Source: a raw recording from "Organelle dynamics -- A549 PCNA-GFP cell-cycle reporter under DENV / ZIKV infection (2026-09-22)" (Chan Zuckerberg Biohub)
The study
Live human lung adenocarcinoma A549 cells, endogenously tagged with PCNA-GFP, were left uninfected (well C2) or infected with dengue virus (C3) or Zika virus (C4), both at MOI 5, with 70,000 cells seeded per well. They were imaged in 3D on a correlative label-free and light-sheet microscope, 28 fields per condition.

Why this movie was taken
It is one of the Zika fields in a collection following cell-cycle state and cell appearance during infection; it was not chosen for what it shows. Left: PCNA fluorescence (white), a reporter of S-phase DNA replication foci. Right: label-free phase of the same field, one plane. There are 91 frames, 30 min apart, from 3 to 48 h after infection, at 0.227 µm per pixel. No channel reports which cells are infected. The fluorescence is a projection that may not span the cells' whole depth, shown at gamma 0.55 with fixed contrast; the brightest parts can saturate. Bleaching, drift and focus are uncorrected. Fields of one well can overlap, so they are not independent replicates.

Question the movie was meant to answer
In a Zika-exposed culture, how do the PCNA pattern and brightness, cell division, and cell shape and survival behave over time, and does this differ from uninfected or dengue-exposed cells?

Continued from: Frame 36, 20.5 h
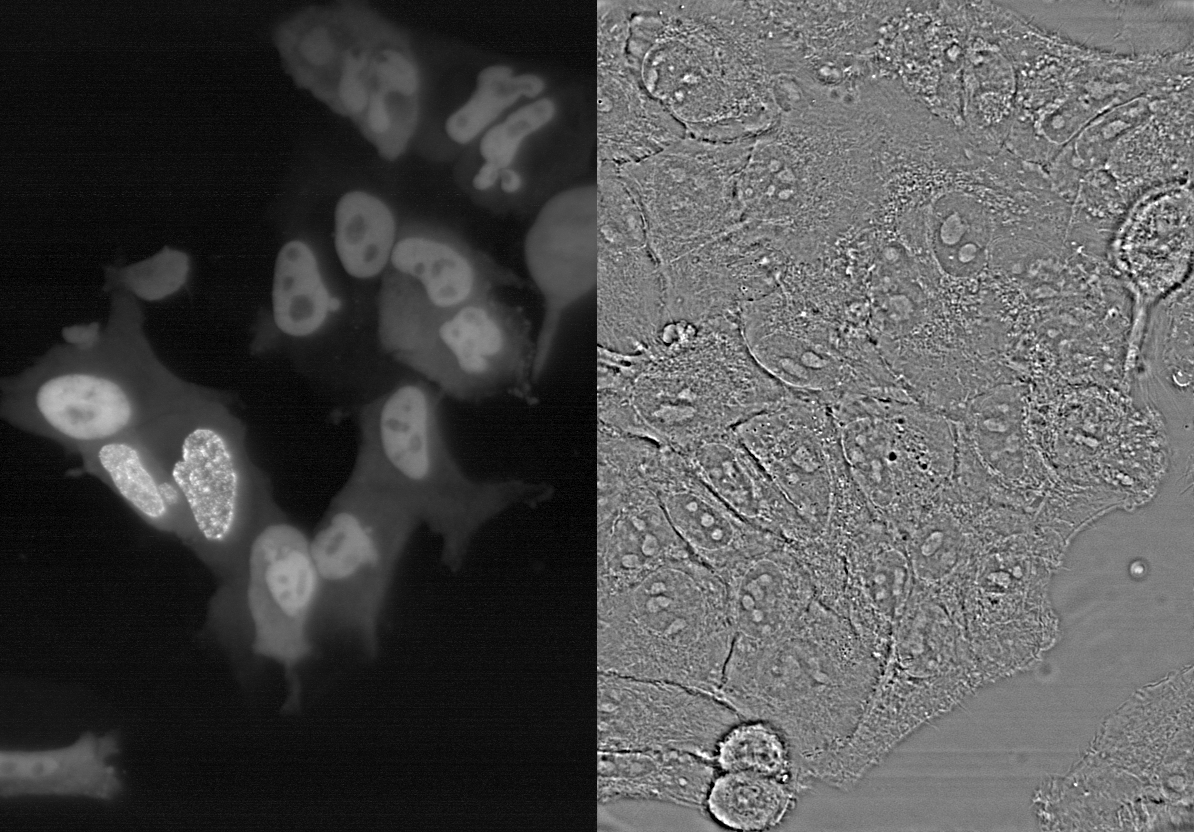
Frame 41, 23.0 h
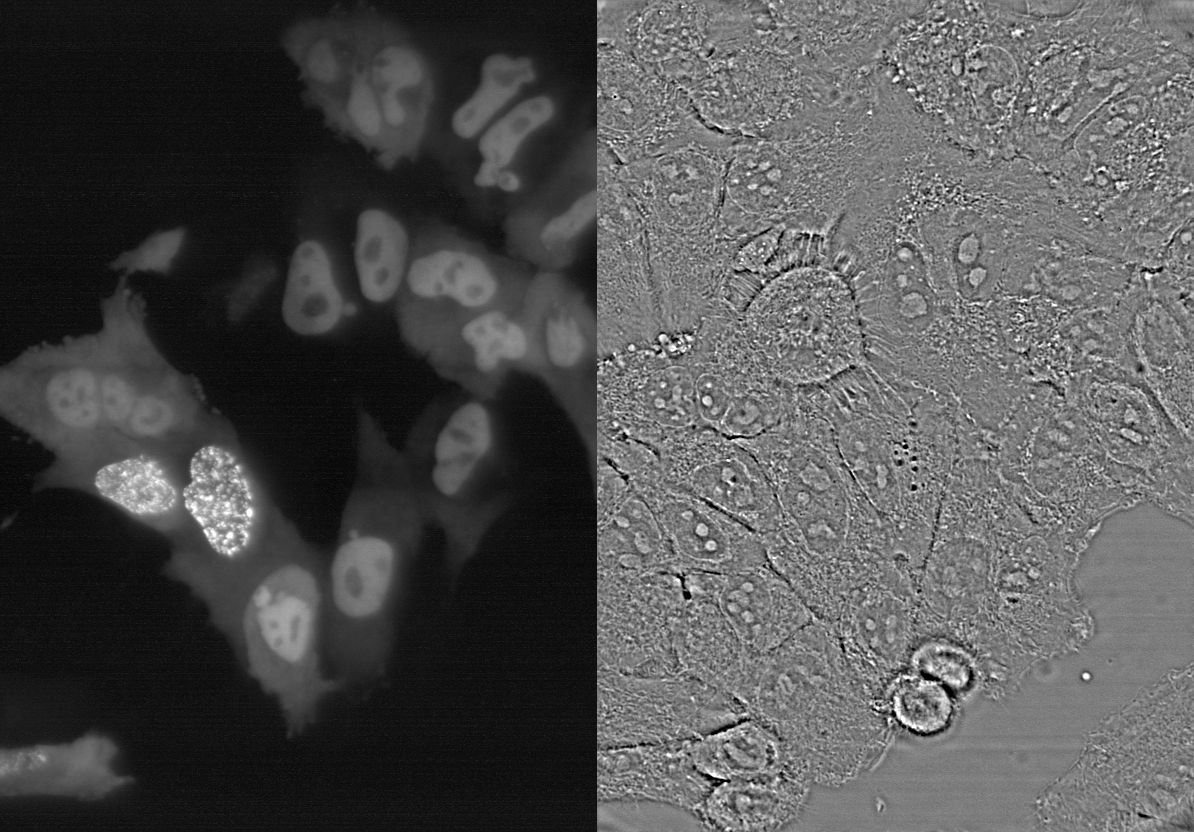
The sheet still divides briskly, but one mitosis ends abnormally. The outermost cell leaves G2 about 2.5 h after losing its foci: at 21 h it is round, PCNA fills it, and a dark band marks the probable metaphase plate. It splits into two lobes by 21.5 h, yet three nucleolated nuclei have re-formed by 22.5–23 h, one of them small. Chromosomes probably segregated unevenly or were wrapped separately. Zika can disturb spindles in neural progenitors, but A549 cells also missegregate without infection.

The edge cell has divided by 21 h, and its daughters spread and rebuild nuclei. The two replicating nuclei brighten and gather coarser foci, moving toward late S, and a cell at the sheet's lower edge newly gains foci by 22.5 h. A lobed daughter nucleus born near 13 h fills out into a smooth oval, so that distortion was temporary; the neighbour touching it, a daughter born near 5 h and still unspeckled, keeps small nuclear fragments.

Among cells without readable PCNA, one shows a chromosome plate at 21.5 h, another divides by 23 h, and a third rounds on retraction fibres, so mitotic entry is not blocked.

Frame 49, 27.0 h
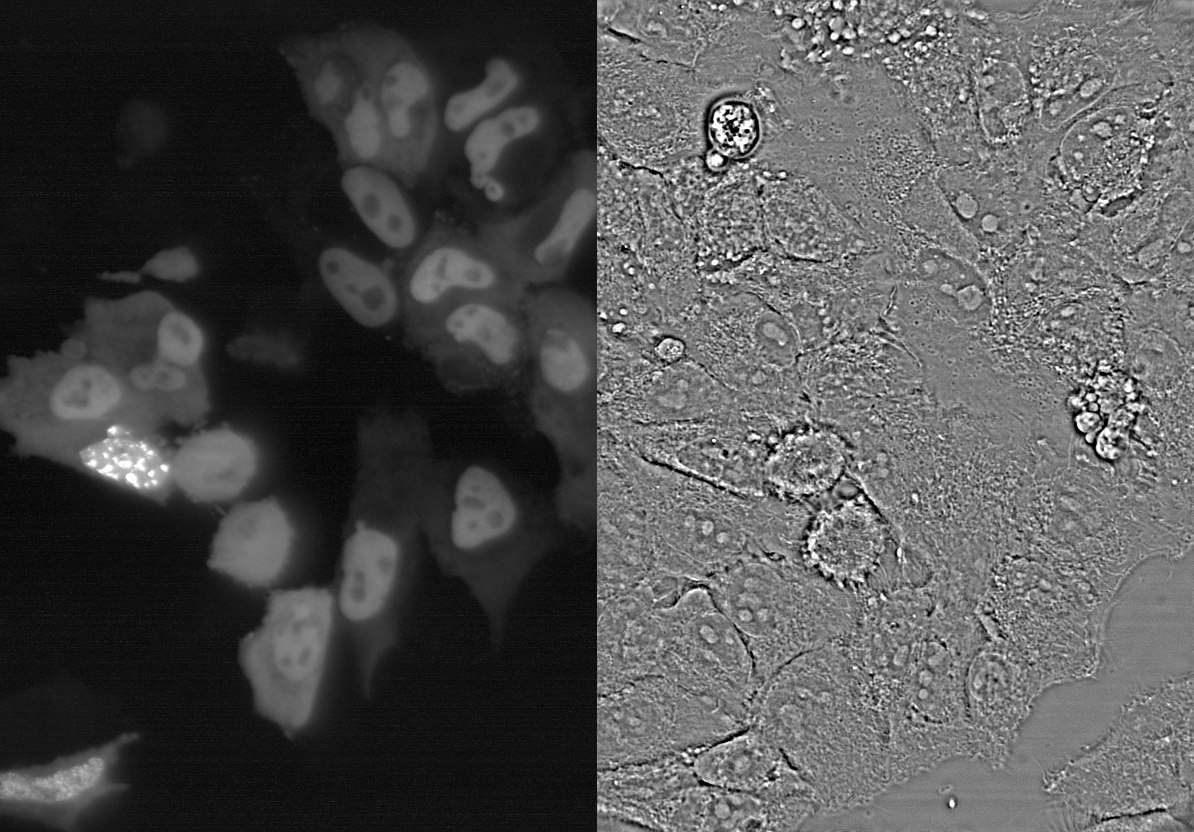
Death now appears alongside continued division. A cell without clear PCNA blebs by 24.5 h and shrinks into a refractile ball that persists, which looks like apoptosis. A second, still spread and nucleolated at 26.5 h, collapses in place into a blebbed mass by 27 h. In other A549 cultures Zika starts to round cells about 24 h after infection (PMC9431523), so infection is a plausible cause, but without an infection marker crowding or failed mitosis remain possible. Blebbing alone is not death: cells near the top divide at 25 h, bleb, then respread.

The brighter replicating cell finishes: large late-S foci at 24.5 h fall to a few specks by 25 h and are gone by 25.5 h. Its S phase, begun near 10 h, lasted about 15.5 h. By 26.5 h the envelope has opened and PCNA fills the still-elongated cell, and by 27 h it is two daughters, so G2 lasted at most about 1.5 h. Its neighbour stays in S with coarsening foci, beside a fragment bearing foci of its own, probably a replicating micronucleus.

The cell rounding at 23 h divides by 23.5 h. In the three-nucleus group two nuclei stay together while the largest moves apart, suggesting one daughter inherited a split nucleus.

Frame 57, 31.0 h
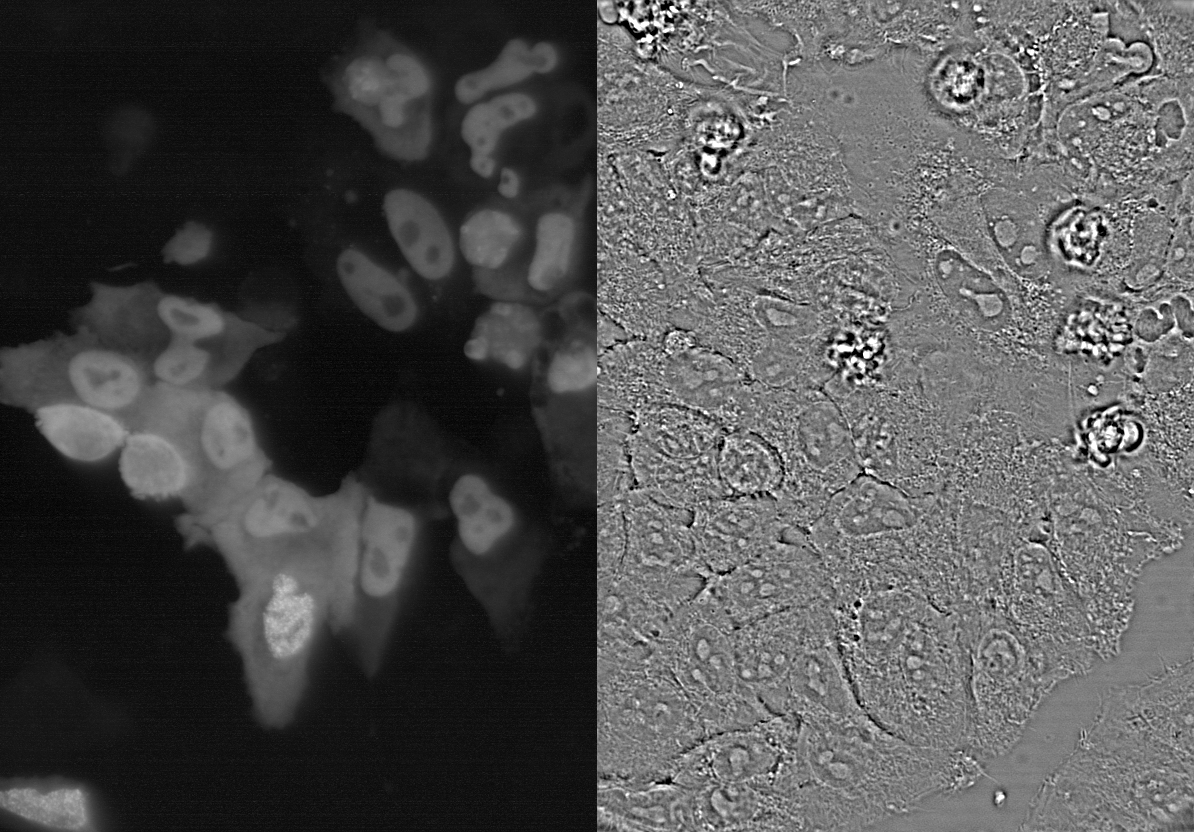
Death becomes the main change, while the cycle still runs. At least four more cells bleb and condense. One at the top, a daughter of the 16.5 h division that left uneven nuclear masses, shrinks from 27.5 h into a persistent refractile ball, and one in the centre fragments by 29 h. Two adjacent PCNA-positive cells with smooth, lobed nuclei, born near 17 h, follow at 29 and 30 h, their PCNA breaking into lumps, so neither died in S phase or mitosis. This looks like apoptosis and suits advancing Zika infection, but the cause is unproven. Smooth, PCNA-excluding bodies near the indented pair resemble vacuoles; watch these. One nuclear bud now looks detached.

The bright replicating cell loses its foci by 27.5 h, as does its micronucleus, supporting shared S-phase timing; its S phase lasted about 14 h. It reaches metaphase at 29.5 h, with chromosomes excluding PCNA along a band, and has two daughters by 30 h. Cells without readable PCNA also round or divide at 28 and 29.5 h. The 27 h daughters rebuild nuclei, and the cell below them enters S by 28 h, nearly 23 h after its birth. In the three-nucleus group the two nuclei sharing a cell touch again from 30 h.

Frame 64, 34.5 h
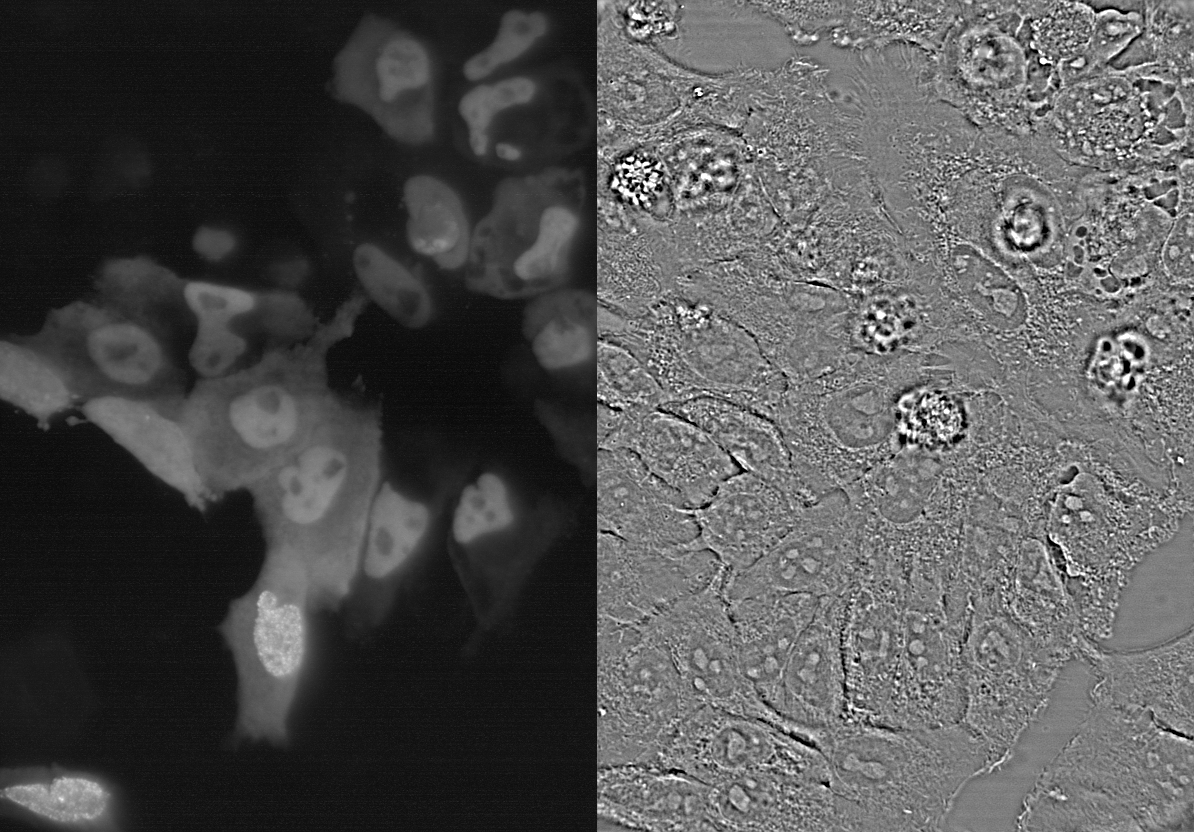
Damage spreads on the side with the indented nuclei, while replication continues in survivors. The sparse vacuoles have multiplied, and a cell with a deformed nucleus now shows PCNA-excluding holes through its cytoplasm. The holes lie inside it, so this is not just gaps between cells. In other work Zika vacuolates human neural progenitors in a paraptosis-like way (PMC9555206), making infection possible here but still unproven.

A central cell without readable PCNA blebs at 33.5 h and condenses by 34 h, probably by apoptosis. Neighbouring PCNA-positive cells promptly push ragged lamellae into that region, helping close the sheet. One PCNA-positive corpse shifts against an oval nucleus and dents it; engulfment is possible, but it may only lie on top.

The central S-phase nucleus still carries many foci after about 6.5–7 h, only halfway through the 13–15.5 h that earlier cells took, and the edge nucleus, in S since about 22.5 h, gathers brighter clusters. The 30 h daughters flatten but lack clear nuclear outlines, unlike earlier daughters. No new mitosis is clear.

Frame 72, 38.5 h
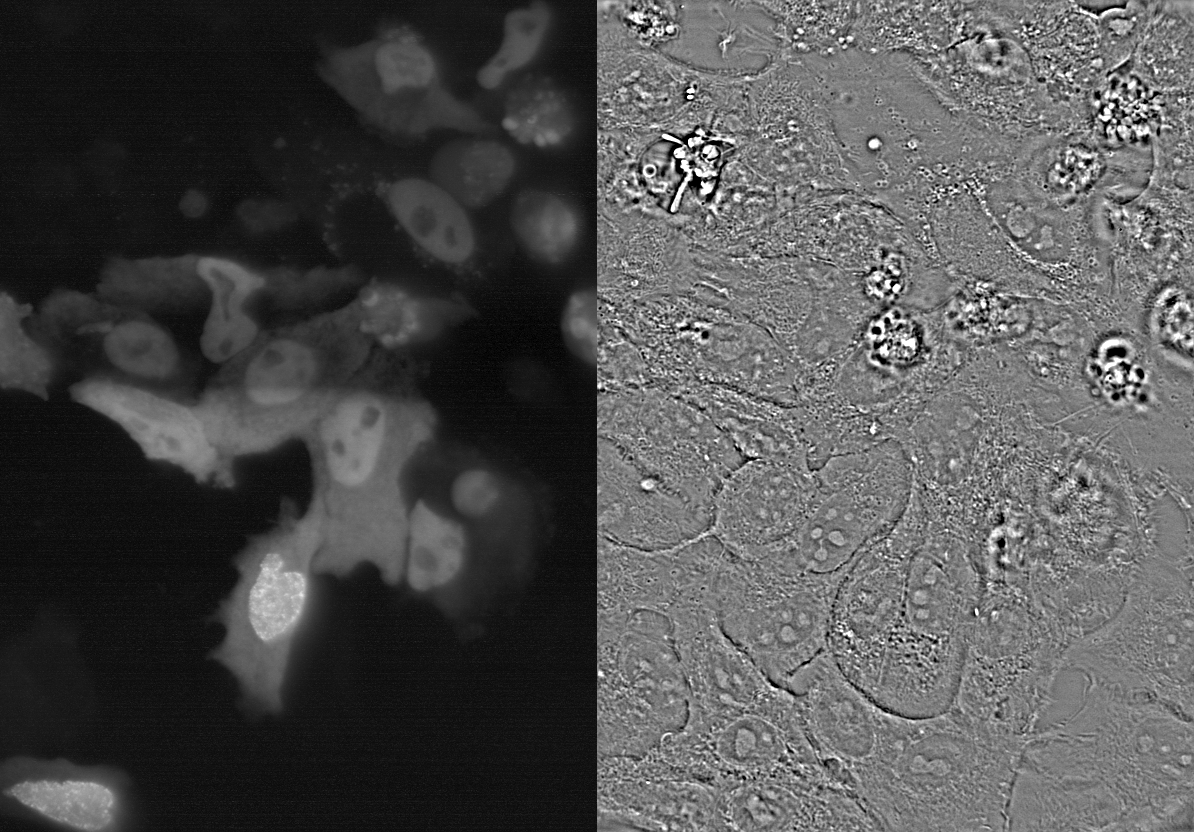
The vacuolated side of the sheet now collapses, which ties vacuolation more closely to death. The cell with PCNA-excluding holes contracts at 36.5–37 h into a rounded body. The budded nucleus's cell follows by 38 h, its PCNA breaking into lumps, and an edge neighbour blebs from 37 h. Advanced Zika damage fits this clustering, though infection in these cells is unproven.

A fourth cell dies nearby: its nucleus condenses around dark holes at 37 h, then becomes a small, dim, smooth ball by 38 h as the cell balloons. PCNA is probably leaking out after nuclear and membrane damage, so death here looks partly lytic.

The two nuclei I called binucleate now part company. One dims and loses its sharp PCNA outline between 35.5 and 37 h, while the other, across a visible border, keeps its PCNA and nucleoli. They are therefore probably two cells, and the first nucleus has likely lost its envelope barrier. The survivor's dent disappears as the overlying corpse moves off, making engulfment unlikely.

The central nucleus still has dense foci about 10.5 h after S-phase onset, which is not unusual here. The edge nucleus has now been in S for about 16 h, at the long end of what earlier cells took. No clear mitosis appears.

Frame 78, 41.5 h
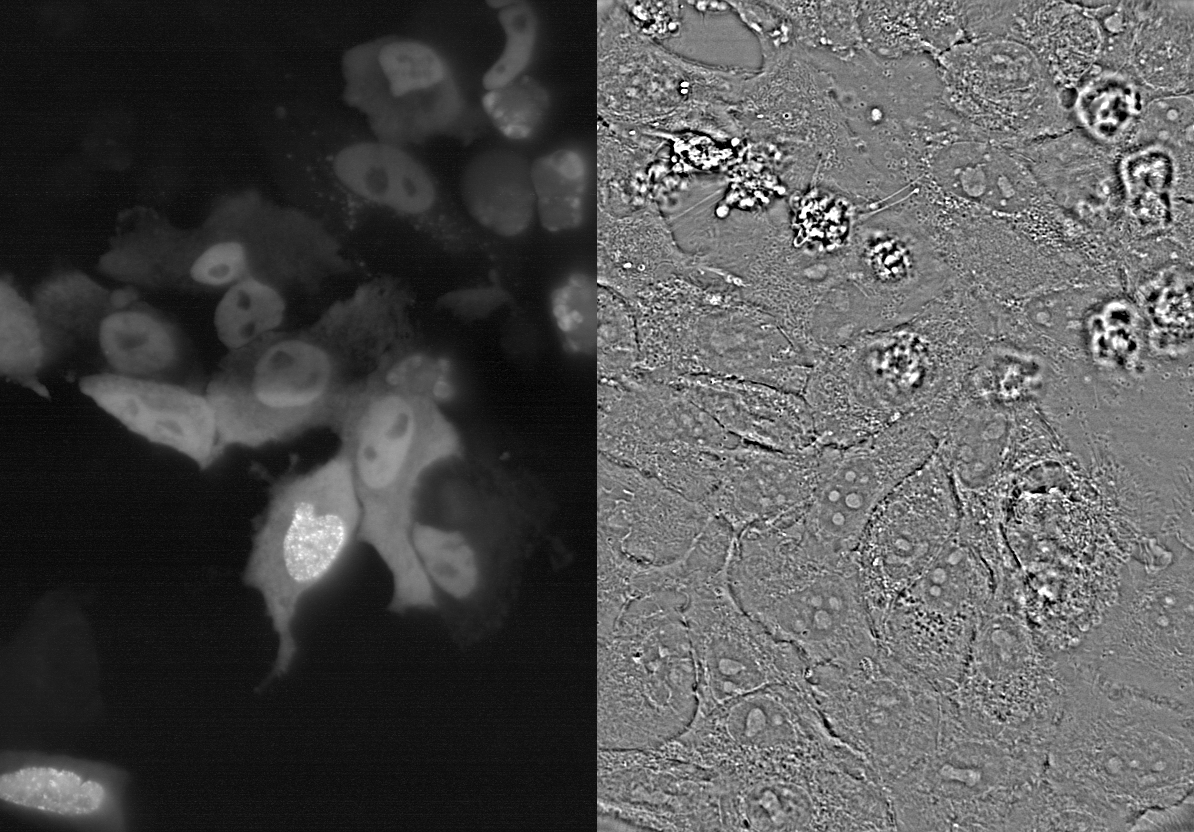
Two nuclei in one cell pull apart without mitosis. They are the pair that one daughter inherited from the abnormal division near 21.5 h: separate until about 29 h, they had joined into a dumbbell from 30 h. The halves now stretch as the neck narrows to a thread at 40 h, and separate ovals with nucleolar gaps remain by 40.5 h. PCNA never floods the cytoplasm and the cell does not round, so the envelope probably stayed closed. Cytoskeletal tension on nuclei that were only touching, overlapping or thinly bridged would do this; it is not one intact nucleus dividing.

The ballooned cell completes its lytic-looking death: its small nucleus keeps PCNA at 39 h but loses it by 39.5 h, leaving a flattened, granular remnant that fades as soluble protein leaks away. Elsewhere, a cell without readable PCNA blebs at 39 h and is a refractile ball by 39.5 h, more like apoptosis.

The central nucleus keeps dense foci about 13.5 h after S-phase onset, still within the earlier 13–15.5 h. The edge nucleus, at about 19 h, has exceeded it, so its replication may be slowed; PCNA foci alone cannot show ongoing synthesis. No clear mitosis appears, and Zika's role remains unproven.

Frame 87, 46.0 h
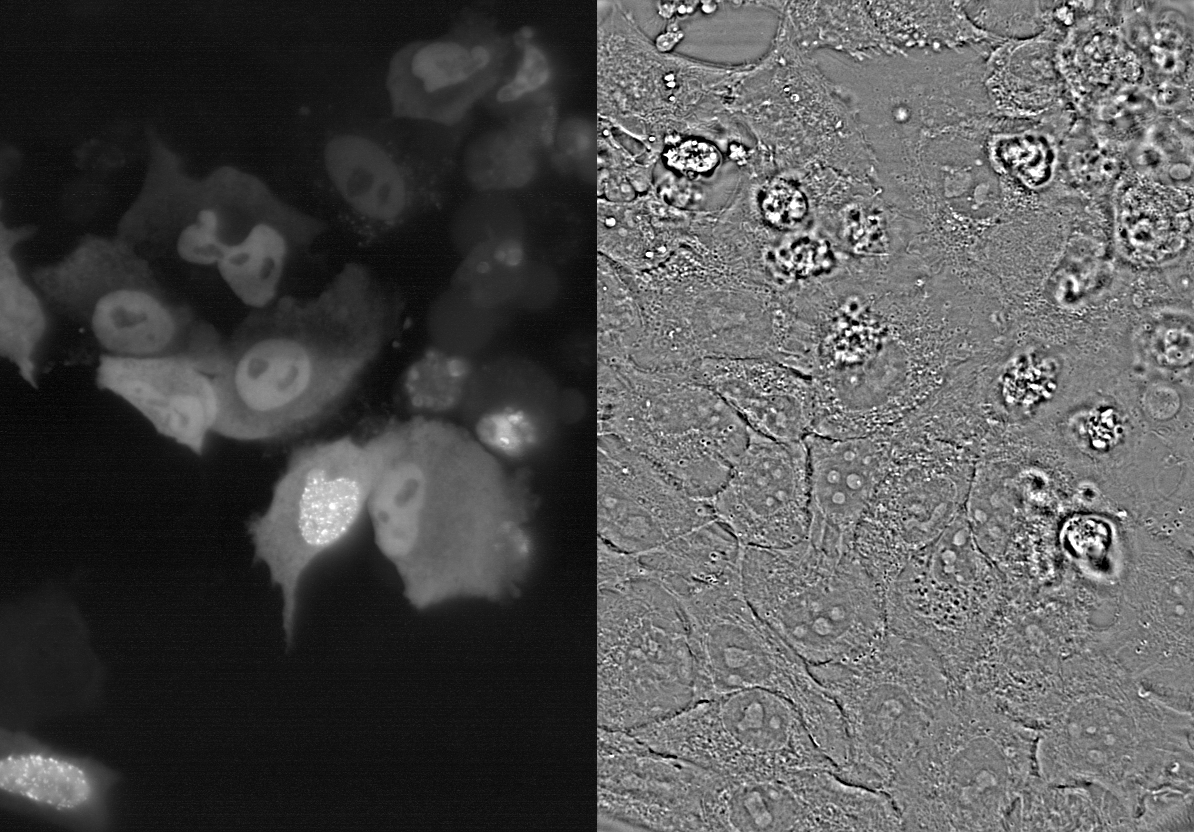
The large granular cell at the sheet's damaged margin dies, extending the local cluster of deaths. Its nucleus shrinks and mottles at 42 h, then by 43 h the cell is a refractile body with lumpy PCNA and thin-walled blebs. This fast collapse resembles apoptosis, and the blebs may mark later membrane failure. Its PCNA-positive neighbour stays healthy-looking and pushes a broad lamella into the vacated space by 43–44 h, probably because lost contact frees its edge to migrate. A nearby surviving cell carries small dark vesicles, so vesicles alone do not predict death. A nearby corpse gradually loses its bright PCNA lumps, as expected when dead cells leak.

The two nuclei sharing one cell become lobed and touch again by 44.5–46 h; a thin bridge may have persisted between them.

The central nucleus still carries dense foci about 18 h after S-phase onset, now beyond the 13–15.5 h of earlier cells, and the edge nucleus has kept foci for about 23.5 h. Both point to slowed replication late in the movie. No clear mitosis appears; Zika remains a plausible, unproven cause.

